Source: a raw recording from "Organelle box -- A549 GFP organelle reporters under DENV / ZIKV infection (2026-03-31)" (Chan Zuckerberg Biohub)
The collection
Live A549 human lung adenocarcinoma cells, each well carrying one GFP-tagged organelle marker, were imaged in 3D every 6 h on a spinning-disk confocal, in two uninfected wells, a dengue-virus well and a Zika-virus well. It records organelles and cell morphology over time under these conditions. With this marker there are 9 dengue, 9 Zika and 18 uninfected fields; fields of one well may overlap and are not independent replicates.

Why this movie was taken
It is one field of the dengue well, C5, not chosen for what it shows. Left: GFP-tagged CLTA, a marker for clathrin-coated vesicles, as a maximum projection that may not span the cells' whole depth (gamma 0.7, fixed contrast; brightest parts can saturate). Right: label-free phase of the same field, one plane. Scale 0.352 µm per pixel. Only 4 frames, at 0, 6, 12 and 18 h after the first; filming began a few hours after virus was added, dose not given. No channel reports which cells are infected. Cells can move, divide or detach unseen between frames. Bleaching, drift and focus are uncorrected.

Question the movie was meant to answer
In a well given dengue virus, do the CLTA signal's distribution and brightness, and the cells' shape, number and arrangement, change over 18 h or stay the same, and how do they compare with uninfected and Zika wells?

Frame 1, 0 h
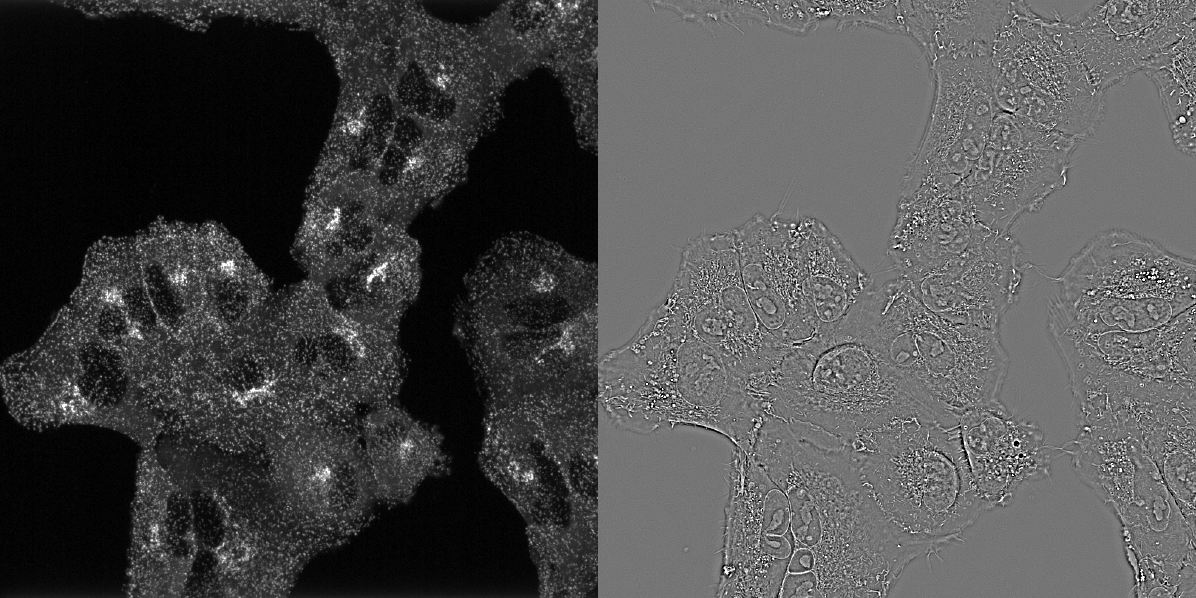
These A549 lung epithelial cells are running clathrin traffic at two main sites, and CLTA, a clathrin light chain, reports both. Fine puncta scattered across each cell are probably coated pits and vesicles at the plasma membrane, mixed with coated endosomes; a projection cannot separate them. The bright patch or ribbon beside most nuclei fits the trans-Golgi network and nearby endosomes, where clathrin and its adaptors sort cargo toward endosomes and lysosomes. Nuclei exclude the diffuse cytosolic pool and appear dark, with some puncta probably lying above or below them.

In other work, dengue virus commonly enters cells by clathrin-mediated endocytosis, replicates on ER membranes and matures through the trans-Golgi. Because filming began hours after virus was added, much of the first entry has probably passed, so the series mainly probes whether later infection alters clathrin distribution or cell health.

At this point the cells look healthy: they lie flat in connected islands with cell-free gaps between, showing thin spread margins, fine protrusions, and intact nuclei with distinct nucleoli. Cells already differ, some having compact juxtanuclear clathrin, others elongated ribbons, and a few more diffuse signal. Nothing shows which cells are infected, so this variation is the baseline, not evidence of a viral effect.

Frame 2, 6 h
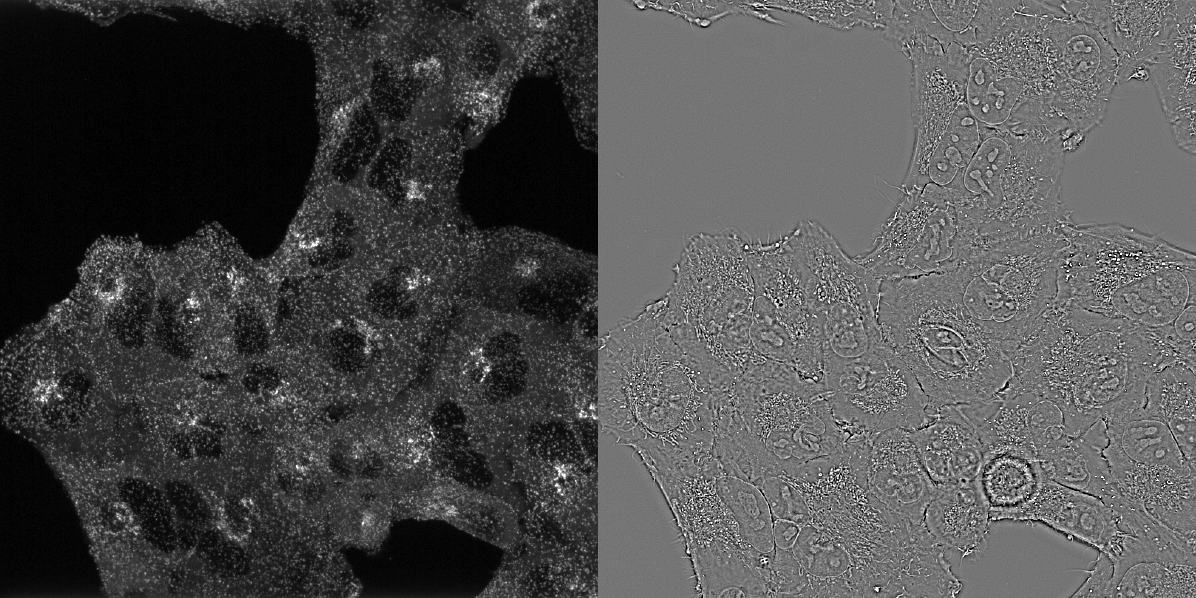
The epithelial cells have spread and migrated into the middle of the channel between the central and right-hand islands, joining them into a nearly continuous sheet; cell cover rises from about 57 to 69% of the field. The channel is now split into a small opening below, about 1,000 µm², and a larger gap above the new contact, about 2,100 µm², while the large gap to the left stays open. A narrow CLTA-poor seam marks part of the new contact, probably where thin cell margins meet. More nuclei occupy this region, but six hours is too long to separate immigration from division.

Clathrin puncta persist throughout the cells, consistent with continued coated-vesicle traffic, though stills cannot show its rate. Several juxtanuclear pools now look like looser clusters than the dense ribbons seen earlier. This could reflect trans-Golgi and endosome rearrangement during migration or division, flattening, focus, or infection; cell identities are uncertain.

One rounded cell-like body stands out in phase without a matching bright CLTA body, so it may be a dying cell lying above the sheet, or a mitotic one outside the projection. Its neighbours remain spread, with no widespread cytopathic effect.

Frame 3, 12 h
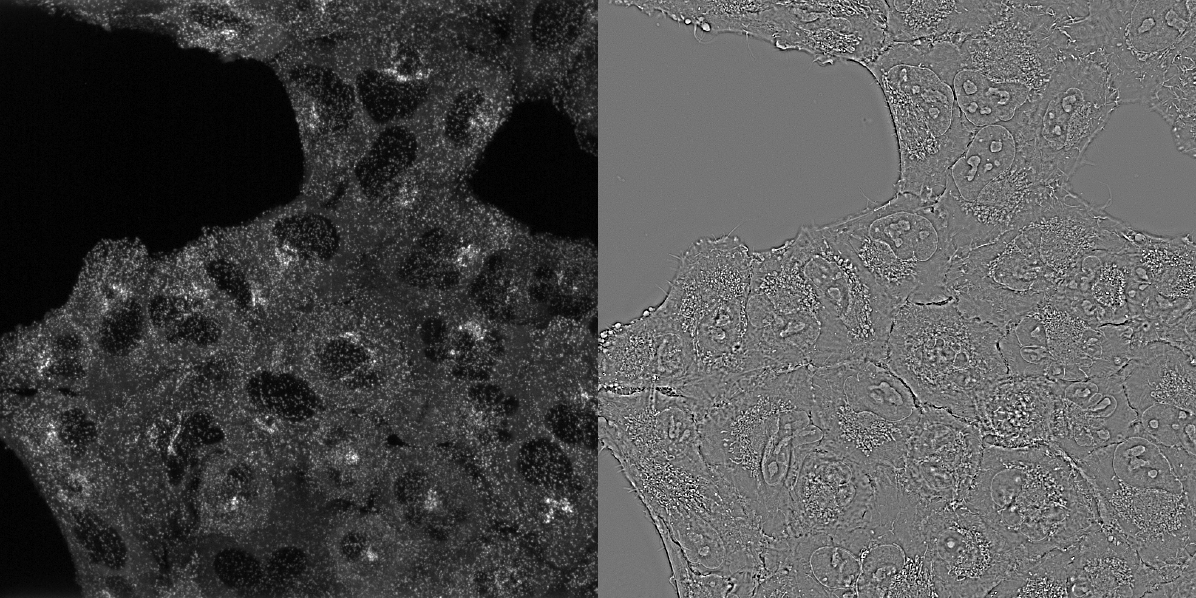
The epithelial sheet has closed the small opening at its lower edge, and cells now occupy that space. The large gap on the left persists, though the cells around it, including the bridge, have advanced into it, shrinking it from about 9,200 to 7,900 µm². Spreading, migration and division could all contribute, and six-hour gaps do not separate them. The earlier CLTA-poor seam is no longer continuous; short dark slits and beaded contact lines mark where neighbours meet, probably as junctions remodel.

A few cells in the crowded sheet now hold nuclei deeply split into lobes. In one, the lobes sit around a granular juxtanuclear region holding its CLTA pool; in another they form finger-like bodies. The lobes keep smooth outlines and nucleoli, so they look like living, deformed or divided nuclei rather than apoptotic fragments; squeezing by neighbours, failed division or a displaced organelle mass could each produce them.

Clathrin puncta still fill the cells, so coated structures persist. Many juxtanuclear pools are small clusters or short arcs, and several crowded lower cells carry a compact pool close to or over the nucleus. Their granular, domed look in phase suggests thicker cells, so crowding could explain this as readily as trans-Golgi rearrangement.

The rounded body is gone from its earlier place; it may have detached, moved or respread. The sheet remains largely intact, with no widespread rounding or loss.

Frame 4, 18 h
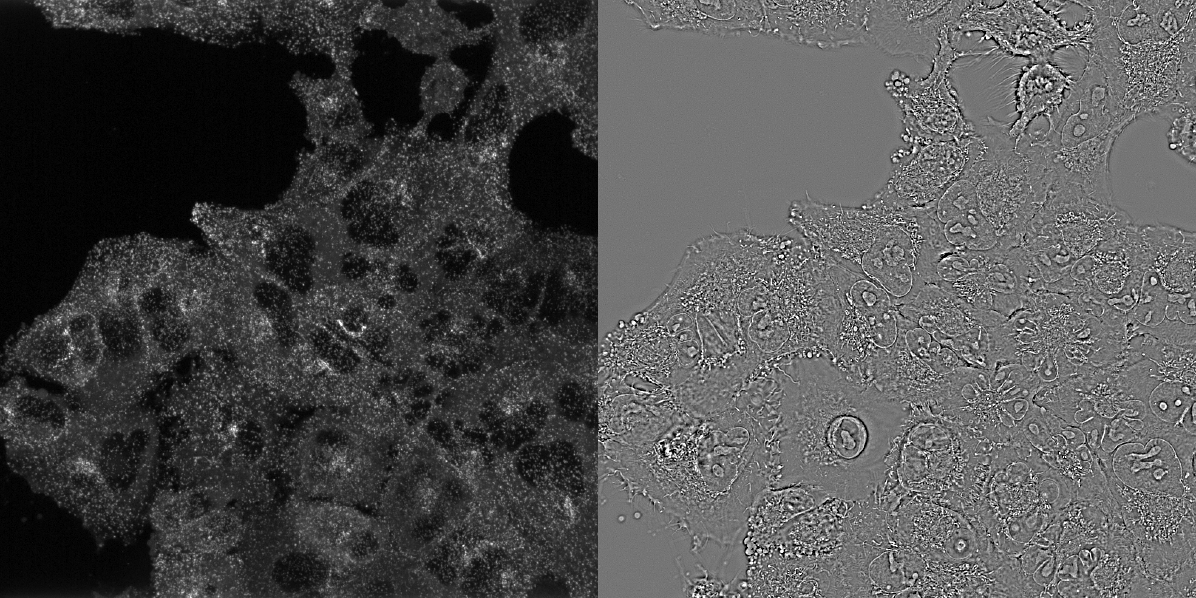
The sheet is now losing cohesion in places. The cell bridge above the main island has opened into a new gap, about 900 µm² in all and crossed only by narrow strands, where one cell has contracted and remains tethered by fine fibres, probably retraction fibres. Its CLTA puncta are about half as dense as in the sheet beside it. Neighbouring edge cells carry bleb-like bodies, and the lowest part of the left margin has pulled back. These changes fit local detachment and stress, though contraction before division is possible for the rounded cell, and beaded edges also occur on uninfected cells.

Several central cells now have nuclei drawn into rosettes: petal-like lobes with smooth outlines and nucleoli, set around a central granular mass, with matching small CLTA-poor areas. More cells show this than at 12 h. The intact outlines argue against apoptotic fragmentation. Failed mitosis remains possible, but the radial layout suggests organelles or cytoskeleton pressing into the nucleus. In other work, Zika and dengue gather ER into a compact viroplasm that dents the nucleus, though dengue's matured only by 48 h (PMC8699624), and perinuclear vimentin lobes nuclei without virus (PMC11647624).

Lower down, a flat, smooth cell holds a compact round nucleus and is edged by CLTA-poor seams. It keeps a nucleolus, a small juxtanuclear pool and puncta about as dense as its neighbours', so nothing shows it degenerating.

Peripheral puncta persist, but most juxtanuclear pools are fainter and more dispersed, with a few thin ribbons remaining. The diffuse cytosolic signal has barely dimmed, so bleaching alone is a poor explanation; trans-Golgi dispersal, cell thickness or focus could contribute. Dengue is a candidate cause, but nothing here marks infected cells.

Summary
These A549 cells use clathrin at the plasma membrane and endosomes, seen as scattered CLTA puncta, and at the trans-Golgi and nearby endosomes, probably the brighter juxtanuclear pools. At 0 h the cells formed flat islands with intact nuclei, and many had compact patches or ribbons of CLTA beside the nucleus. By 6 h spreading and migration, perhaps with division, had joined the islands, and several juxtanuclear pools had loosened. By 12 h the sheet had closed its lower opening and become crowded; many pools were small clusters or arcs, and a few nuclei were lobed. By 18 h the sheet had opened a new gap in the upper bridge, where a contracted cell hung by fine fibres, and edge cells bore bleb-like bodies. Several central cells had petal-like nuclear lobes around a granular centre. Most juxtanuclear pools were faint or dispersed, but scattered puncta remained. The system thus went from growing and joining to local stress, without general collapse. Endocytic rate was not measured.

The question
The movie answers this partly. Within this field, CLTA distribution changed: the brightest pools fell from 18 h to about two thirds of their 0 h contrast over cytosol, while scattered puncta persisted, slightly dimmer and sparser. Cell cover rose from 57 to about 75%, with joining at 6 and 12 h and local retraction at 18 h. More nuclei occupied the field by 12 h, but division and immigration cannot be separated.

A small comparison with other fields helps. Spreading, dimming puncta and some loss of pool contrast also occur in three uninfected fields, so they are not specific to virus. Pool contrast kept about 75–89% of its starting value there, against 66–78% in two dengue fields and 74–78% in one Zika field: a modest difference with overlap. Clustered small nuclear lobes look commoner at 18 h in the dengue and Zika fields than in the uninfected ones, but the count is noisy. Beaded edges occur without virus. The Zika field shows a large patch of cell debris at 12 h, more severe damage than here. With few fields per well and infected cells unmarked, no change can be assigned to dengue.

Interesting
1. Several central cells acquire petal-like nuclei, a few by 12 h and more at 18 h, with nucleoli kept in the lobes and a granular mass at the centre. Occasional small extra nuclear bodies were present at 0 h. A flavivirus viroplasm can dent the nucleus, though dengue's was slow to mature (PMC8699624); perinuclear vimentin can lobe nuclei without virus (PMC11647624); failed mitosis is also possible, and clathrin stabilises spindle fibres (PMC3567983), so tagging might matter. I am confident of the shapes, unsure of the cause. Test with DNA, lamin, ER, vimentin and dengue-antigen stains, and frequent imaging.

2. Juxtanuclear CLTA fades more than the diffuse pool, which uniform bleaching would not produce. In other work dengue and Zika dispersed the Golgi by 48 h (PMC8648732), so trans-Golgi or adaptor rearrangement is possible, though uninfected fields also fade somewhat and crowding or focus could contribute. My confidence is moderate. Test with TGN46, AP-1 and AP-2 staining alongside a viral antigen, using full-depth stacks.

3. At 18 h a contracted, tethered cell and a flat, smooth cell sit near intact neighbours. The first has about half the puncta density of the sheet, fitting retraction or mitotic rounding; the second keeps normal puncta, a nucleolus and a small pool, so it may simply be a thin, well-spread cell. I am confident of the forms, not the fates. Test with caspase, membrane-integrity and mitotic markers plus dengue antigen.

